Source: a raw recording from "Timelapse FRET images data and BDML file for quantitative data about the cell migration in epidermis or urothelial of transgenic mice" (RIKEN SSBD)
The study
The authors use intravital two-photon imaging to compare cell movement in ear epidermis and bladder urothelium of anaesthetised adult mice expressing the ERK FRET sensor EKAREV. Across the collection, tissue is unwounded, needle-wounded (skin) or laser-ablated (bladder); some wounded mice received a MEK inhibitor.

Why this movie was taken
It is one of several recordings of unwounded bladder urothelium; the file name indicates use for tracking nuclear displacement. No wound or drug is recorded. Grey is the YFP (FRET) channel alone, excited at 840 nm; it is not a ratio, so brightness does not report ERK activity. The label looks cytoplasmic with dark nuclei (EKAREV-NES, inferred), although the archive lists the nuclear form. Single panel, 512 x 512 pixels, 0.764 µm/pixel (about 391 µm across). 61 frames, about 15 min apart, 0 to 899 min; frame 14 is black (missing). Each frame is one optical plane, apparently chosen from a z-stack; focus varies, so the layer in view and brightness can change for optical reasons. Frames are not aligned, so whole-field jumps can be animal or stage motion. Smoothed lightly; fixed contrast, gamma 0.7.

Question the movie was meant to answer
How much, if at all, do cells in unwounded urothelium change position over hours?

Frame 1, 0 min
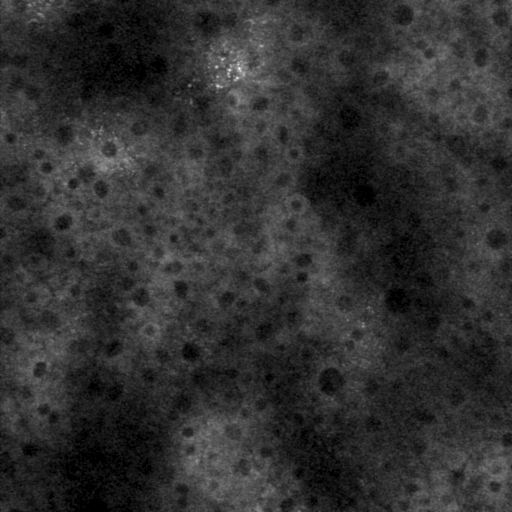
The bladder's lining is a stretchable barrier, probably cut here at a slant through several of its layers. Large umbrella cells, often polyploid or binucleate, seal the lumen with tight junctions and uroplakin plaques; smaller intermediate and basal cells lie beneath, anchored to a vascularised lamina propria. In adult mice this epithelium is known to turn over very slowly unless injured, so its cells have little reason to travel. ERK signalling can drive collective migration in wounded epithelia, and this unwounded tissue gives the baseline: do neighbours keep their places over 15 hours?

At the start the sheet looks intact, with no gap or cleared area suggesting damage. The sensor fills the cytoplasm and is largely excluded from the nuclei, which stand out as dark discs that can serve as position markers. Most are roughly 8-14 µm wide, densely scattered as expected of intermediate or basal cells; a few reach nearly 20 µm and probably belong to umbrella cells. Bright granules cluster in a few places, one group around a nucleus, perhaps autofluorescent lysosomes or other vesicles of superficial cells. The broad dim areas probably reflect folds or depth differences rather than missing cells. One frame cannot show movement, so the pattern of neighbouring nuclei is the reference.

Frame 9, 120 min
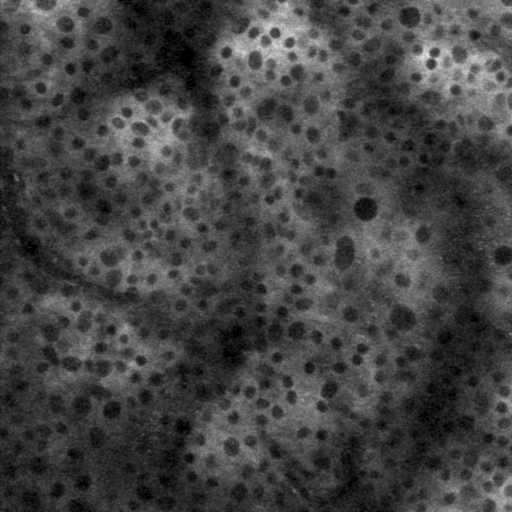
The urothelium shows no clear sign of migration in these two hours, but its nuclei spread slightly apart, as if the bladder wall were being stretched or its folds smoothed. Between 15 and 105 min the area they span widens by about 6%, in both directions; a change of tilt about one axis would not do this.

By 120 min closely packed nuclei about 8-10 µm wide, probably of basal or intermediate cells, fill most of the field. They replace the granule cluster that persisted through 105 min, which fits a deeper cut there and granules belonging to more superficial cells. Nuclei also now fill areas that were dim at the start, supporting depth over missing cells.

Two large nuclei, probably of umbrella cells, jump together by 12-13 µm in the first 15 min, come back about 8 µm by 30 min and then drift slowly, as expected if the bladder or animal moved. Their separation grows from about 85 to 89 µm, in line with the widening. A large oval nucleus, or a touching pair in a binucleate cell, is clear at 15 and 120 min but faint between, so it probably left focus rather than travelled. Few small nuclei can be matched one by one from the start, so slow rearrangement among deeper cells remains possible.

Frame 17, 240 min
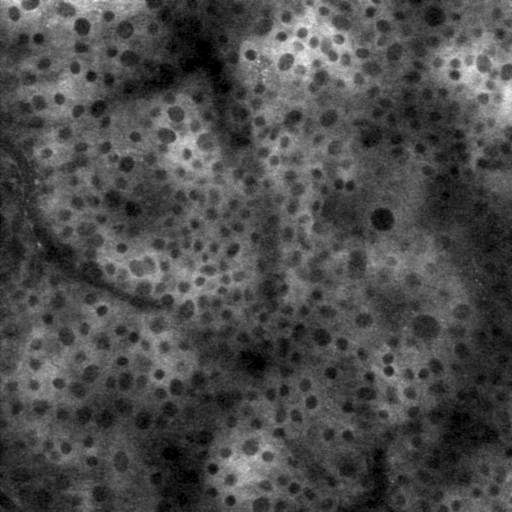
The urothelium again holds its cell order: the sheet is carried sideways, and neighbouring cells show no clear exchange of places. The round, probably umbrella-cell nucleus stays nearly still until 180 min, then lies about 14 µm away by 225 min. Nuclei across the field shift the same way by broadly similar amounts, and so do the dark grooves, probably mucosal folds. A passive move of the bladder or animal explains this better than migration; small regional differences could reflect stretch or tilt.

The round nucleus and the second large one below it remain about 87-88 µm apart. A close pair of small nuclei, probably of intermediate or basal cells, also keeps its place beside the round nucleus to within 2-3 µm, so at least some smaller cells can now be followed and are holding position too. The oval nucleus fades at 165 min, returns at 180 and fades again by 240, supporting focus rather than travel. Most small nuclei remain unmatched, so local rearrangement is not excluded.

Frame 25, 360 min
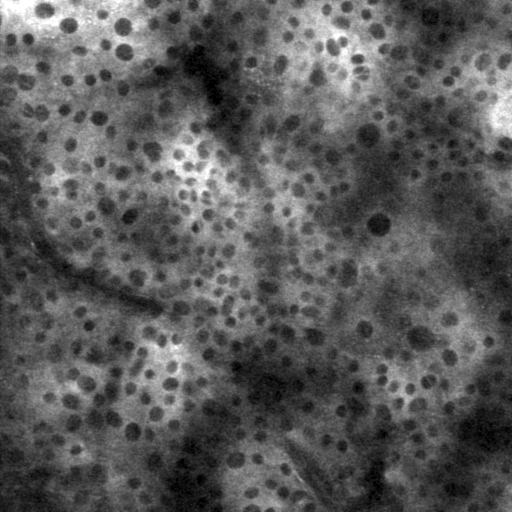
The urothelium still behaves as a cohesive sheet, drifting gradually with no clear exchange of neighbours. The round, probably umbrella-cell nucleus moves about 6 µm, while its large neighbour and a vertical pair of small nuclei beyond it move about 9-10 µm, all in broadly the same direction. The two large nuclei end about 92 µm apart, up from 88. Slight stretch or tilt of the bladder wall could explain this; one cell creeping is less likely, because the small pair near it shifts similarly. The close pair beside the round nucleus also keeps its place to within about 3-4 µm.

Beneath the long groove, granules appear around 300-315 min and then fade, while crowded small nuclei come into view there by 345-360 min. This probably means the optical plane passes from superficial into intermediate or basal cells, rather than cells arriving. The oval nucleus sharpens again by 255-285 min, as expected from focus. Many small cells remain untraceable, so limited rearrangement is still possible.

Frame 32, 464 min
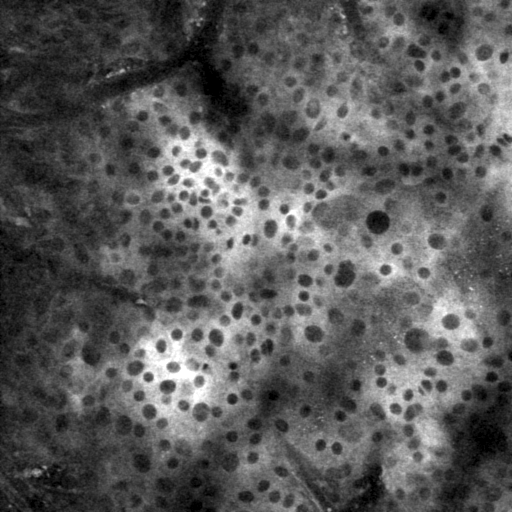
The urothelium keeps its neighbour order while the sheet widens slightly and its height relative to the optical plane changes. The round umbrella-cell nucleus ends about 2 µm from its 360-min place and its large neighbour about 4 µm away. The vertical pair beyond them holds to 1-2 µm, and the oval nucleus stays within 3-4 µm of its place relative to the round one. The two large nuclei are now about 95 µm apart, up from 92. Nuclei across the field also move apart, by about 1% in each direction, so a gentle stretch or unfolding of the bladder wall explains this better than tilt or one cell creeping.

Around 450 min a broad polygonal cell body appears around the round nucleus, strengthening its umbrella-cell identity. Granules come into view nearby, as expected of a more superficial cut. On the opposite side, nuclei give way from 420 min to fibrous texture, probably lamina propria, so those epithelial cells have likely left focus rather than been lost. The dark branching channels sharpen there too; I called them mucosal folds, but some may be blood vessels.

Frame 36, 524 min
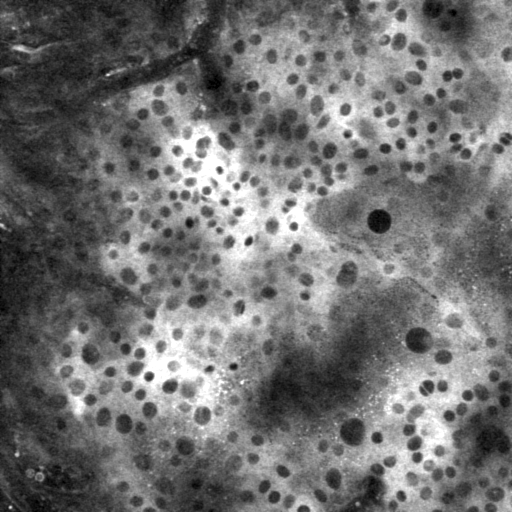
The urothelium keeps its cells in place while the optical plane reaches further into the superficial layer, unevenly: it advances by 494 min, partly reverses at 509, and goes furthest at 524. The round umbrella-cell nucleus, its large neighbour and the oval nucleus each shift only about 1-2 µm over the hour. The two large nuclei are about 95 µm apart, essentially unchanged.

A third large nucleus, about 20 µm wide, emerges from 479 min, probably in another umbrella cell. As it sharpens, two small nuclei beside it fade without moving apart, as expected if they lie deeper. The large neighbour now lies within a broad cell with a thin, straight border and peripheral granules, strengthening its umbrella-cell identity. The spreading dark zone next to it may be lumen entering the plane. Far from these cells, some small nuclei sharpen near the fibrous region, supporting lost focus over lost cells there.

One small nucleus stays split by a bright cleft throughout, more like a grooved nucleus or binucleate cell than a division in progress.

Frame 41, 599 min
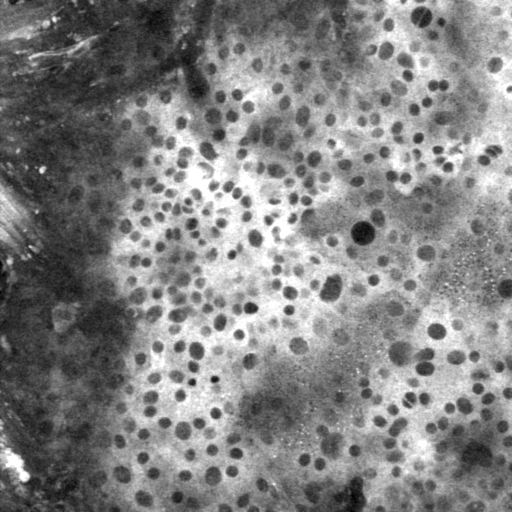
The urothelium moves as one sheet while its cells keep their arrangement. Its cells stay within about 1-2 µm until 584 min; by 599 the round umbrella-cell nucleus, its large neighbour, the oval nucleus and small nuclei far from them have all shifted about 13-18 µm the same way. The two large nuclei remain about 96 µm apart, and the vessel-like channel and a bright spot in the lamina propria move with the epithelium, so the bladder or animal probably shifted.

At 539 and 599 min the plane cuts deeper, and the third large nucleus and umbrella-cell borders fade. Three smaller nuclei, probably of intermediate cells, appear beneath the round nucleus's cell both times, in the same arrangement relative to it within about 2 µm. Cells in two layers therefore kept register for this hour, the best evidence so far against sliding between them. The dark zone shrinks at both times as nuclei appear, consistent with lumen leaving the plane.

In one bright patch a nucleus is a pale oval at 539 min, a rod at 554 and a compact dot at 569-584, while the nucleus beside it looks dented at 554-569 and rounder again after. This may be a condensing nucleus, a leukocyte squeezing between cells, or different depths through one irregular nucleus. The cleft nucleus shows no progress toward division.

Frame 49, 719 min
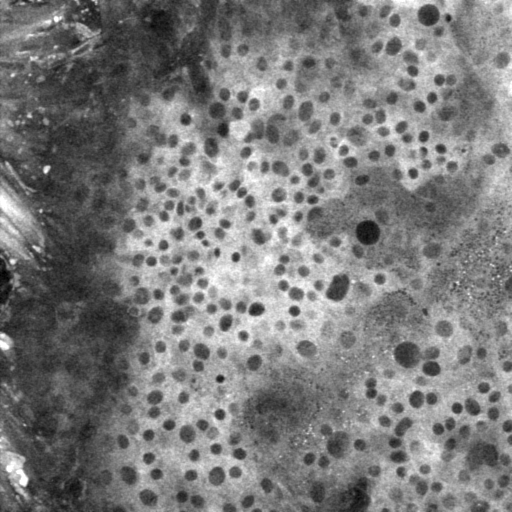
The urothelium keeps its layers in register for two more hours while the optical plane moves toward the lumen and partly back. The round umbrella-cell nucleus, its large neighbour, the oval nucleus and distant small nuclei all drift only about 4-5 µm the same way, so the tissue probably moves passively; the two large nuclei are about 97-98 µm apart.

By 644-674 min the round nucleus's broad cell hides the nuclei beneath it. At 719 two reappear, probably in intermediate cells, within about 1-3 µm of their 599-min places relative to it, which strengthens the case against sliding between layers. Another large nucleus, probably of an umbrella cell, sharpens by 659-674 beyond this cell and then fades, and the dark zone grows and shrinks again, consistent with lumen crossing the plane.

Two nuclei with bright clefts at 599 look whole at 719, favouring grooves over division or the binucleate alternative I offered earlier for such a nucleus.

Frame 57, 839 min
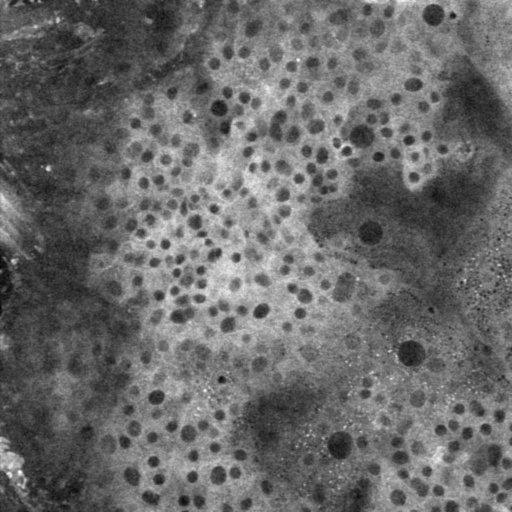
The urothelium holds its cell order for two more hours, but the round umbrella-cell nucleus gradually loses its contrast. Sensor signal over it rises from about an eighth of that in its cytoplasm at 719 min to a quarter by 809 and over a third by 839, while its own cytoplasm dims. The other large nuclei show no such steady rise and are dark again at 839. Sensor may be leaking in or being exported less well, although a nucleus slowly leaving the plane could look similar.

The round nucleus, its large neighbour, the oval nucleus and distant small nuclei shift only about 1-5 µm, broadly the same way, and the two large nuclei remain about 97-98 µm apart. The plane cuts deeper at 779 and 824 min, bringing the same three smaller nuclei, probably of intermediate cells, into view around and beneath the round nucleus. They match their 719-min places relative to it within about 2 µm, so repeated returns now argue strongly against sliding between layers here.

By 839 min the plane lies furthest toward the lumen: umbrella-cell granules and two other large nuclei sharpen, while small nuclei beside the large neighbour fade. The dark zone beside that neighbour spreads again. A separate dark area is continuous with the round nucleus's dim cell, so it may be umbrella-cell cytoplasm with little sensor rather than lumen.

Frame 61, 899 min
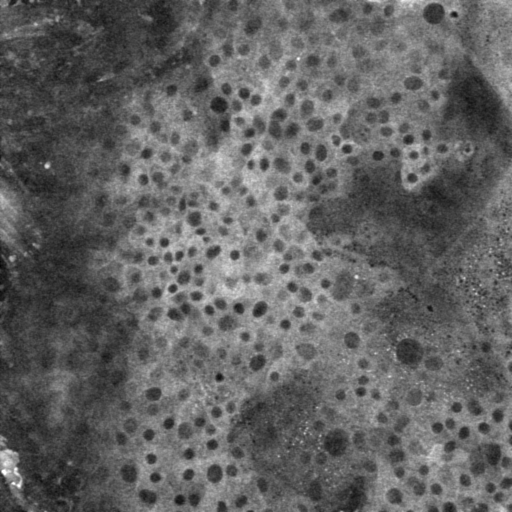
The urothelium still holds its neighbour order in the last hour, but two umbrella-cell nuclei fill with sensor. The round nucleus, already less dark than it was, still excludes sensor at 854 min. By 869 its disc is as bright as its dim cytoplasm, and by 884-899 slightly brighter, with small dark dots inside. By 899 another large nucleus beyond it, still dark at 884, has become a similar pale, dotted disc. The dots are probably nucleoli: in another recording, where the sensor is targeted to nuclei, similar dark dots interrupt the filled nuclei.

The plane at 884 is close to that at 839, and the oval nucleus and large neighbour look as before, so depth explains this poorly. The nuclear envelope has probably ruptured or broken down, or export of the sensor has failed, from damage or early death; mitosis is less likely. Neither cell is visibly extruded, and nothing here reports why they changed.

The large neighbour, oval nucleus and distant nuclei shift together by only 2-4 µm. Over 15 hours, traceable cells are mainly carried with the tissue, with no visible neighbour exchange; many deeper cells remain unfollowed.

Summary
The urothelium works as a layered, stretchable barrier: broad umbrella cells seal the lumen over smaller intermediate and basal cells, which rest on lamina propria. The sensor fills cytoplasm, so dark nuclei mark cell positions. The unwounded sheet stayed continuous and moved in two ways. It shifted as a whole, at 15 min, by 209-225 min, through 360 min and, by about 13-18 µm, at 599 min, probably from bladder or animal motion. It also slowly widened: nuclei moved apart in both directions, enlarging the area they span by about 15-20% over 15 hours, fastest in the first hour or so. The two large nuclei separated with it, from about 85 to 98 µm. This suggests the bladder wall was stretched or its folds smoothed. Focus changes revealed different layers. From 599 to 824 min the same three deeper nuclei repeatedly reappeared within about 1-3 µm of their places relative to the round umbrella-cell nucleus, so the two layers stayed in register there; a lamina propria landmark kept its place too, to about 3-4 µm. Late on, two umbrella-cell nuclei filled with sensor. I saw no clear division, extrusion or neighbour exchange.

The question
Partly answered. Followed urothelial cells ended tens of micrometres from where they began; the large neighbour's nucleus, for example, lay about 40 µm away at 899 min. Most of this was shared movement of the tissue, plus a smooth spreading that carried neighbours apart without reordering them. Within it, nearby cells usually kept their relative places to about 1-4 µm over each hour or two. The clearest evidence is the joint jump at 599 min and the deeper nuclei returning at 599, 719, 779 and 824 min. Most small nuclei could not be followed singly from 0 min, so slow or local rearrangement in deeper layers remains possible. Nothing here tests ERK's role. A raw displacement measure would mix cell movement with tissue drift and stretch.

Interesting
1. Two umbrella-cell nuclei fill with sensor within about half an hour of each other. The round one loses contrast gradually from about 720 min, reaches the brightness of its dim cytoplasm at 869 and then slightly exceeds it; the second changes between 884 and 899. Small dark dots, probably nucleoli, remain inside. The envelope may have ruptured, or dying cells may have lost nuclear export. Confidence is moderate for sensor entry, low for the cause. Full z-stacks, a DNA label and a membrane-permeability dye would separate these explanations.

2. The sheet widens by about 8-10% in each direction. Bladder filling or pressure could stretch the wall, with umbrella cells spreading to cover it; smoothing folds is an alternative, and tilt about one axis is unlikely. Of two other unwounded recordings, one shows almost no net widening and the other widens and then partly recovers, so it is not a fixed feature. In an earlier study, stretch raised ERK activity in mouse urothelium (PMC5112504), so it could matter for the sensor. The widening is fairly sure, its cause is not. Three-dimensional tracking while controlling bladder volume would test it.

3. A small nucleus in a bright patch looks irregular from about 494 min, then rod-like at 554 and dot-like at 569-584, while its neighbour is briefly dented. It may be a condensing nucleus or a leukocyte moving between cells. Confidence is low, because different depths through one irregular nucleus could mimic this. Faster z-stacks with a leukocyte marker and a caspase reporter would decide.

